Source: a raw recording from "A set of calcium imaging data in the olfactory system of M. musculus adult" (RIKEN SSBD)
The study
In vivo two-photon GCaMP imaging of the adult mouse olfactory system, from sensory neurons to mitral/tufted cells, comparing activity during nasal airflow and during odors at several dilutions.

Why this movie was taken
It is one of many trials in a series pairing guaiacol or acetophenone with periodic or continuous nasal airflow. The file label indicates guaiacol 1:1000 with periodic airflow, inferred as one artificial sniff per 0.6 s. The signal is thought to come from mitral/tufted cell dendrites in glomeruli (inferred); the GCaMP variant is not recorded. Both panels show the same 509 x 24 µm strip, 0.66 µm per pixel. Top: fluorescence in gray. Bottom: dF/F against the mean of 47-52 s, with a 4 µm blur: black no change, red +30%, yellow +80%, white +150% or more, blue -25%, cyan -50%. The 207 frames, 0.106 s apart and each the mean of 3 scans, cover 47.0-68.8 s of a 76 s recording. Stimulus times are not recorded; odor onset near 54 s is inferred from other trials. Motion, bleaching and detector offset are uncorrected, so some changes may not be calcium.

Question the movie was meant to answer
Does the calcium signal change with periodic airflow and around the odor period, and if so where and when along the strip?

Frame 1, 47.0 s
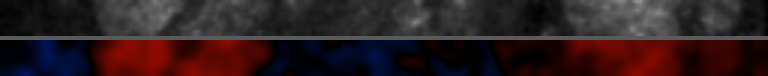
The strip most likely crosses a row of glomeruli on the olfactory bulb surface, where the apical tufts of mitral and tufted cells receive input from sensory axons. The brighter GCaMP territories, roughly 55 to 80 µm wide and separated by dimmer gaps, fit the size of mouse glomeruli (median effective diameter 78 µm [PMC12686850]). Each glomerulus normally collects axons from sensory neurons expressing one odorant receptor, so neighbours can respond independently. Inhaled air carries odorant to those neurons, and other work shows that many also respond to the mechanical force of airflow. Glutamate from their axons then depolarizes the tufts and lets calcium in, while local interneurons limit and shape the response. The trial asks how guaiacol alters activity already paced by artificial sniffs.

Before the inferred odor onset, the glomeruli are not equally active. Calcium signal in two adjacent territories near one end, and in a large one near the other, is roughly 10–18% above its own 47–52 s mean, while the stretch between them and one outer edge sit near or slightly below theirs. Such patchiness argues against a uniform brightness change. These tufts may be near the peak of an airflow-driven cycle, but a spontaneous burst or tissue motion could look the same in one frame.

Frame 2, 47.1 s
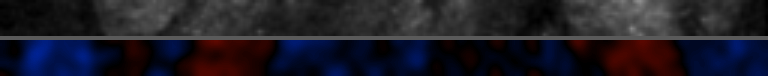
The glomerular tufts are probably coming down from a shared high point, but not in step. Of the two adjacent active territories, the outer one falls from roughly 15% above its mean to about its mean within 0.1 s, while its neighbour halves from about 12% to 6% and stays slightly elevated. Near the other end, the brightest territory also keeps about half its signal, and the one outside it slips just below its mean. Different sensory drive, or different local inhibition, could make neighbouring glomeruli decline separately once an airflow pulse ends.

Calcium may not explain all of it. GCaMP usually takes a few hundred milliseconds to dim after calcium falls, so a near-complete loss in one frame is fast, and much of the strip dims together. A small shift of the tissue in depth, from breathing or heartbeat, could add to the drop. If airflow is responsible, the same territories should rise again about every 0.6 s; one fall cannot yet show that rhythm.

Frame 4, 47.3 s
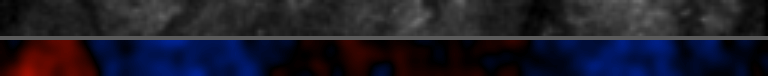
The glomerular tufts at the edge of the strip are becoming active while those that started high fall below their own means. The edge territory climbs over two frames from about 8% below its mean to about 10% above, up to nearly 20% locally, a rise fast enough for GCaMP to follow a burst of calcium entry. Meanwhile the two neighbouring territories and the bright one near the other end sit about 7–9% below theirs. The edge's neighbour had already sunk to 15% below one frame earlier and is starting back up, and the middle of the strip is only faintly raised.

This opposite timing weakens the earlier suggestion of a shared dimming. The rise fills one territory up to its border, which does not move sideways, favouring a glomerulus-specific response, though depth motion remains possible. The lag of about 0.3 s after the first group's high would be half of a 0.6 s sniff cycle. Perhaps the edge glomerulus receives later sensory drive, or is released from inhibition; repetition must show whether airflow sets this order.

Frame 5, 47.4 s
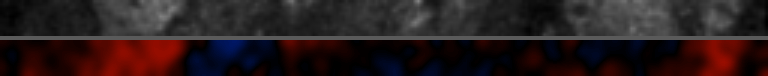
A second set of glomerular tufts is becoming active just as the edge territory loses most of its rise. The territory beside it climbs from about 7% below its mean to about 16% above, and the outer territory near the far end rises similarly, to about 14%. These two lie roughly 400 µm apart, so their joint rise suggests shared input, possibly an airflow pulse. The next territory inward stays slightly below its mean, while the large bright one near the far end only recovers to about its mean, so the response still differs by glomerulus.

The earlier half-cycle idea looks less secure: the edge glomerulus now leads its neighbour by only about 0.1 s, more like a short delay than opposite phase. Differences in sensory onset or local inhibition could set that delay. Bright structures do not shift sideways, but the edge territory's quick drop is fast for GCaMP, so depth motion may contribute. One return after about 0.4 s does not establish a 0.6 s rhythm.

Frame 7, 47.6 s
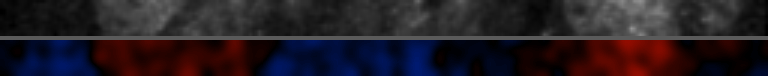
The glomerular tufts appear to take turns within one airflow cycle, and the group that was high at the start is active again. The second territory from the near edge peaks near 19% above its mean and then falls to about 6%, while the next one inward rises from about 8% below to 6–7% above. At the far end, the outer territory returns almost to its mean as the large bright one climbs to about 12% above, up to 18% locally. The edge glomerulus and middle stretch now dip about 5% below theirs.

This closely matches the pattern 0.6 s earlier, as expected if each artificial sniff drives these tufts, and the same territories also faded first after that high. Glomerulus-specific sensory latency, perhaps sharpened by local inhibition, could set the order. Since each mean averages over the cycle, a dip may simply be its trough. One repeat remains thin evidence, and the rapid falls still allow some depth motion.

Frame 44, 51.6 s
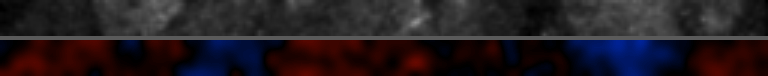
The glomerular tufts are still in the same rhythmic state four seconds later, which makes entrainment by the artificial sniffs more likely. In the latest cycle the edge glomerulus leads. Its neighbour and the outer far-end territory follow about 0.1–0.2 s later, the large bright one is still up when they fade, and the edge rises again after about 0.6 s. That order matches the first cycle, so each glomerulus seems to keep its own delay after a pulse, plausibly set by its sensory input and local inhibition. The current frame catches the edge and middle modestly raised while the large bright territory is still in its trough.

The edge's neighbour climbs within about 0.2 s but declines over roughly 0.3 s, a shape that suits calcium entry followed by slower GCaMP decay. This weakens my earlier appeal to depth motion for the falls, without excluding it. Swings differ by glomerulus: about 15–20% either side of the mean in the edge's neighbour and the outer far-end territory, 10–15% in the large bright one, and only 5–10% in the edge and middle. No sustained rise suggests an odor response yet.

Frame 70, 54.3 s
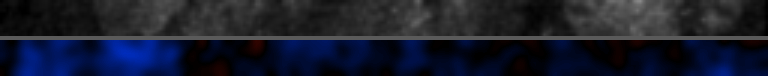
The glomerular tufts are still following the airflow rhythm around the inferred odor onset, with no sustained guaiacol response yet. In the latest cycle the edge glomerulus and middle stretch rise first, and the edge's neighbour and outer far-end territory follow, peaking about 0.2 s later at roughly 13–15% above their means. The large bright territory and the third one in are still raised as the edge dips, so the earlier order survives, though activity overlaps more than "taking turns" implied.

The edge's neighbour swings by about 30–35% from trough to peak, no wider than before, but its whole cycle has slid down slightly, with troughs near 20% below its mean and peaks near 10% above. That slow slide began before any odor response, so drift in its baseline must be allowed for later. Most of the strip dims together at the end of the cycle, yet the same strip under continuous airflow showed almost no such rhythm in another trial, so heartbeat or breathing motion is an unlikely source. If odor has entered, it may not yet have reached the receptors, or these glomeruli may respond weakly to it.

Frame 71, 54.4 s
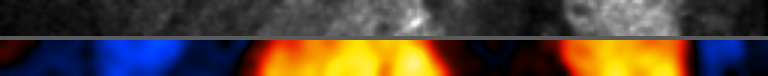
Guaiacol has probably reached the sensory neurons, and selected glomerular tufts answer it strongly. Within one frame, the middle stretch and the large bright territory go from about their means to roughly 60–90% above, several times their airflow swings. So abrupt a rise suggests a synchronous volley from sensory axons, whose glutamate depolarizes the mitral/tufted dendrites and lets calcium in. The active middle spans about 115–120 µm, wide for one mouse glomerulus, which typically measures under 100 µm in any direction [PMC12686850], so it may be two; both parts rise together, and nothing here separates them.

The response stops at sharp borders, while the edge's neighbour and the outer far-end territory stay about 20% and 12% below their means. Depth motion would hardly raise some glomeruli and spare those beside them; different receptors would. The low ones are still no deeper than an ordinary trough, so odor-driven inhibition is not shown. The large territory usually lagged the middle but now rises with it, perhaps because strong drive shortens its delay. My suggestion that these glomeruli might respond weakly was wrong for this group.

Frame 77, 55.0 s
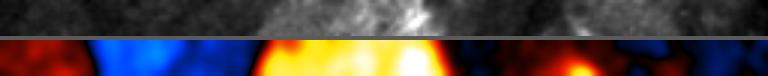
The glomerular tufts now answer guaiacol as discrete sniff-locked pulses. The large territory peaks near or above 150% at about 54.5 s, and both it and most of the middle group sink to roughly 10–15% above their means by 54.9 s, probably as sensory volleys stop between sniffs and calcium is cleared. The middle group then surges back within one frame, about 0.6 s after its first rise. The large territory stays near its mean, so my idea that strong drive shortens its delay holds for the first pulse at most. Adaptation or inhibition may delay or weaken its second response. A spot about 15–20 µm wide at its margin fires with the middle group, perhaps a juxtaglomerular cell process.

The outer far-end territory and then the edge glomerulus still rise modestly, to about 15% above their means. At its expected time the edge's neighbour barely rises, from about 23% to 16% below its mean, then sinks to about 30% below, deeper than any earlier trough. That now favors odor-linked suppression, perhaps lateral inhibition by interneurons or reduced sensory drive.

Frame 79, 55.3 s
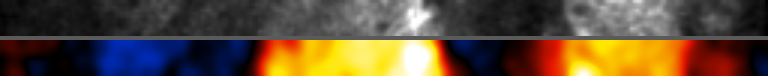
The large glomerulus does answer the second odor pulse, but later and more gradually than the middle group. Its tufts climb from near their mean to about 40% and then 65–70% above it over two frames, while the middle group has already peaked and started down. Its lag behind the middle is again about 0.1 s, part of the roughly 0.2 s seen under airflow alone, so the near-synchrony of the first pulse was probably an exception. A slower build-up suggests sensory axons firing less synchronously, or releasing less glutamate after the first volley, with local inhibition as an alternative. The response is still below its first peak and may not have topped out. The marginal spot led its glomerulus by about one frame, consistent with a separate cell process.

The edge's neighbour recovers only from about 30% to 15% below its mean as the edge glomerulus fades. Its suppression therefore seems to ease within the sniff, perhaps because some airflow drive still gets through. The outer far-end territory rises to about 15–20% above its mean, an airflow-sized peak.

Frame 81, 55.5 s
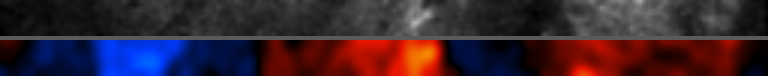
Guaiacol drive is ending for this sniff, and the glomerular tufts are clearing calcium before the next one. The large glomerulus had already topped out at about 65–70% above its mean, less than half its first peak, and falls to about 12% above within 0.2 s. Sensory adaptation, reduced transmitter release or local inhibition could each explain the smaller second pulse. Its outer neighbour stays about 13–19% above its mean, so these two do not decline in step. A drop this quick suggests a fast GCaMP, though some depth motion cannot be excluded.

The middle group decays unevenly: its outer part is down to about 10% above its mean and its inner part to about 20%, while the bright process at its inner border remains near 45%. That would fit two glomeruli, or one dominated by a strongly active dendrite.

The edge's neighbour sinks again, to about 25% below its mean, so its easing was brief. A weak sniff rhythm probably persists there on a lowered baseline.

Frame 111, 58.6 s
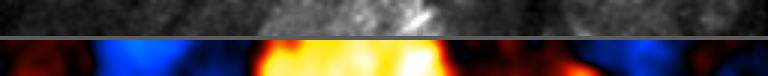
Guaiacol keeps driving the glomeruli sniff by sniff three seconds later, but their responses have diverged. The middle group still surges to roughly 100% or more above its mean, sinks to about 5–20%, and rebounds after about 0.6 s. The large glomerulus still follows about 0.1 s later, but its peaks have stepped down over successive sniffs, from about 65% on the second pulse to about 35%, and it now falls about 15% below its mean between pulses. Because the middle stays strong, failing odor delivery is unlikely. Adaptation in one receptor's sensory neurons, weaker release from their axons, or growing local inhibition fits better; glutamate imaging in other work found input to mitral/tufted dendrites adapting at some glomeruli and not others [PMC8059884].

The spot at the large glomerulus's margin still peaks with the middle group and stays raised while its surroundings are low, strengthening the case for a separate process.

Suppression of the edge's neighbour persists: it swings only between about 26% and 10% below its mean, so airflow drive is blunted but not silenced. The outer far-end territory behaves differently. It still peaks about 10–18% above its mean on most sniffs, but it no longer falls to 15–20% below between them, so its smaller swing looks more like a weak, slow odor excitation filling the troughs than shared inhibition.

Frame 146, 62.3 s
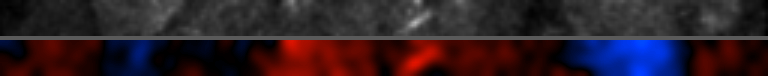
Guaiacol's strong drive collapsed at about 60.5 s, probably because odor delivery stopped, and most glomeruli are back under airflow control. The middle group's full-strength pulses last until 60.0 s, then shrink sniff by sniff to about 75%, 40%, 20% and now roughly 10–15% above its mean, with troughs 10–15% below. It still rises about every 0.6 s, so the artificial sniffs continue.

The edge's neighbour is released from suppression within a single sniff: at 60.6 s its tufts jump to about 18% above their mean, as high as before odor, while the middle group still responds at about half strength. Its later peaks are lower, near 5%, and its troughs return to 15–20% below. So abrupt a recovery strengthens the case for odor-linked suppression, without separating lateral inhibition from reduced sensory drive. The outer far-end territory also peaks near 19%, with troughs still at or above its mean.

The large glomerulus instead fails to answer the 60.5 s sniff at all and stays about 10–20% below its mean throughout the cycle, with almost no airflow peak. Lasting adaptation of its sensory neurons, depressed transmitter release or persistent local inhibition could explain this. Its neighbours' recovery makes general bleaching or depth drift less likely. The marginal spot no longer fires, suggesting that its pulses depended on odor.

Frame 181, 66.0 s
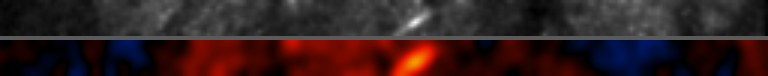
Airflow still paces the glomerular tufts, but recovery after guaiacol is uneven. The large glomerulus has partly recovered: it cycles between about 15% below its mean and just under it, having briefly risen above it near 64.5 s, and its shallow rise follows the middle group's by about 0.2 s. Its old delay is thus returning, as expected if adapted sensory input, depressed release or inhibition is wearing off.

The whole middle group now answers each sniff more strongly than before odor, peaking about 20–25% above its mean instead of 5–7%. The bright process at its inner border leads this growth, climbing over successive sniffs from a core peak near 25% to nearly 80%. It rises within about 0.2 s and fades more slowly without moving sideways, which favours calcium entry, though a thin process is sensitive to depth shifts. It may be one dendrite whose cell bursts readily on modest airflow input; its identity is unknown. Residual guaiacol in the air or raised excitability could both enlarge the group's response.

The edge's neighbour swings from about 24% below its mean back almost to its mean, so its airflow response is present. Its peaks have slid down steadily since odor ended, as have those of the outer far-end territory, which looks more like a shared slow change or drift than continuing suppression of one glomerulus.

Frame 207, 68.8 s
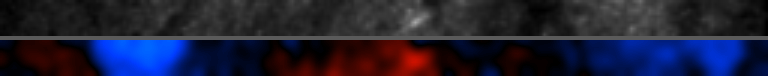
The glomerular tufts have returned to their pre-odor airflow sequence, but not to their pre-odor strengths. The edge and middle glomeruli rise first, the edge's neighbour and outer far-end territory follow about 0.1–0.2 s later, and after 0.6 s the edge and middle are rising again. The large glomerulus now peaks about 3–5% above its mean, roughly 0.2 s after the middle group, though it still sinks about 17% below. Its lost airflow response was therefore reversible, as expected if receptor adaptation, release depression or inhibition is wearing off.

The middle group still swings by about 35–40% on each sniff, three to four times its pre-odor range, so its enlarged airflow response has not worn off.

The edge's neighbour swings from about 26% below its mean to about its mean, wider than during odor, so its airflow drive has largely recovered on a lower baseline. The outer far-end territory has slid in the same way, which points to drift or a shared slow change as much as to lasting inhibition.

The bright process again reaches about 65–80% at its core, then drops to its mean or below between sniffs. Its dendrite, if that is what it is, probably fires a fresh burst each cycle rather than holding odor-evoked calcium.

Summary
Sensory axons drive mitral/tufted dendrites in glomeruli, where interneurons shape the response; the GCaMP signal probably reports the resulting dendritic calcium. From 47 to 54.3 s, the tufts follow a rhythm of 0.6 s, with swings of about 5–20% around their means. The edge and middle glomeruli lead, and the others follow by about 0.15–0.25 s. At 54.4 s, probably as guaiacol arrives, the middle group and large glomerulus rise abruptly, to about 100% and near or over 150% at first peak. The middle group, possibly two glomeruli, then pulses strongly on each sniff until 60.0 s, and its pulses collapse over 60.5–61.7 s. The large glomerulus falls from about 65% on its second pulse to 35% by 58.2 s and 25% by 60.1 s. It loses its airflow peak after 60.4 s and partly regains it from about 64.5 s. The edge's neighbour sits 10–30% below its mean during odor, jumps back to 18% above it at 60.6 s, then slides down while keeping its airflow swings.

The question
Yes, the signal changes with both, so the movie answers clearly where and when, but only partly why. The airflow rhythm appears in most glomeruli: the 47.0 and 47.6 s frames show the same territories raised one cycle apart. In other trials of the same strip under continuous airflow, this rhythm is almost absent before odor, so the air pulses cause it and heartbeat or breathing motion does not. The strong odor response is confined to the middle group and large glomerulus, begins at 54.4 s, and stays sniff-locked for about 6 s. The 58.6 s frame shows the two diverging while the edge's neighbour is low. The outer far-end territory shows only a weak filling of its troughs. Unrecorded stimulus times mean that odor and sniff timing are inferred, and without a blank-odor trial, baseline drift is not fully separated from slow responses.

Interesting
First, the middle group gains airflow responsiveness after odor, most strongly in the bright process at its inner border. It dips near 62 s, then by 66 s swings three to four times its pre-odor range, with the process reaching nearly 80%. The paired continuous-airflow guaiacol trial lacks these pulses, so they need air pulses; after acetophenone with periodic airflow the same group keeps pulsing even more strongly. Residual odor in the airflow, rebound from inhibition or raised excitability could explain it. Measuring odor concentration in the airflow and imaging axon terminals alongside dendrites would separate them.

Second, the large glomerulus fades while the middle group persists, then recovers over seconds. I am fairly confident of this difference. Receptor adaptation, release depression or inhibition could cause it; habituation after a longer, 30 s odor was traced to reduced peripheral input [PMC4585128]. Imaging sensory-axon calcium and glutamate release, with a GABA-B block, would test this here.

Third, the edge's neighbour drops during odor while keeping a weak rhythm, and recovers within one sniff when the strong response collapses. Guaiacol under continuous airflow does not lower it, and neither does acetophenone with periodic airflow, so guaiacol may be reducing its airflow-driven activity. Lateral inhibition is possible, but suppressed calcium in mitral/tufted cells was nearly always matched by reduced glutamate input in other work [PMC8059884]. Its later slide, shared with the outer far-end territory, may be drift. Repeated trials with blank air, axon imaging and silencing of interneurons would test this.

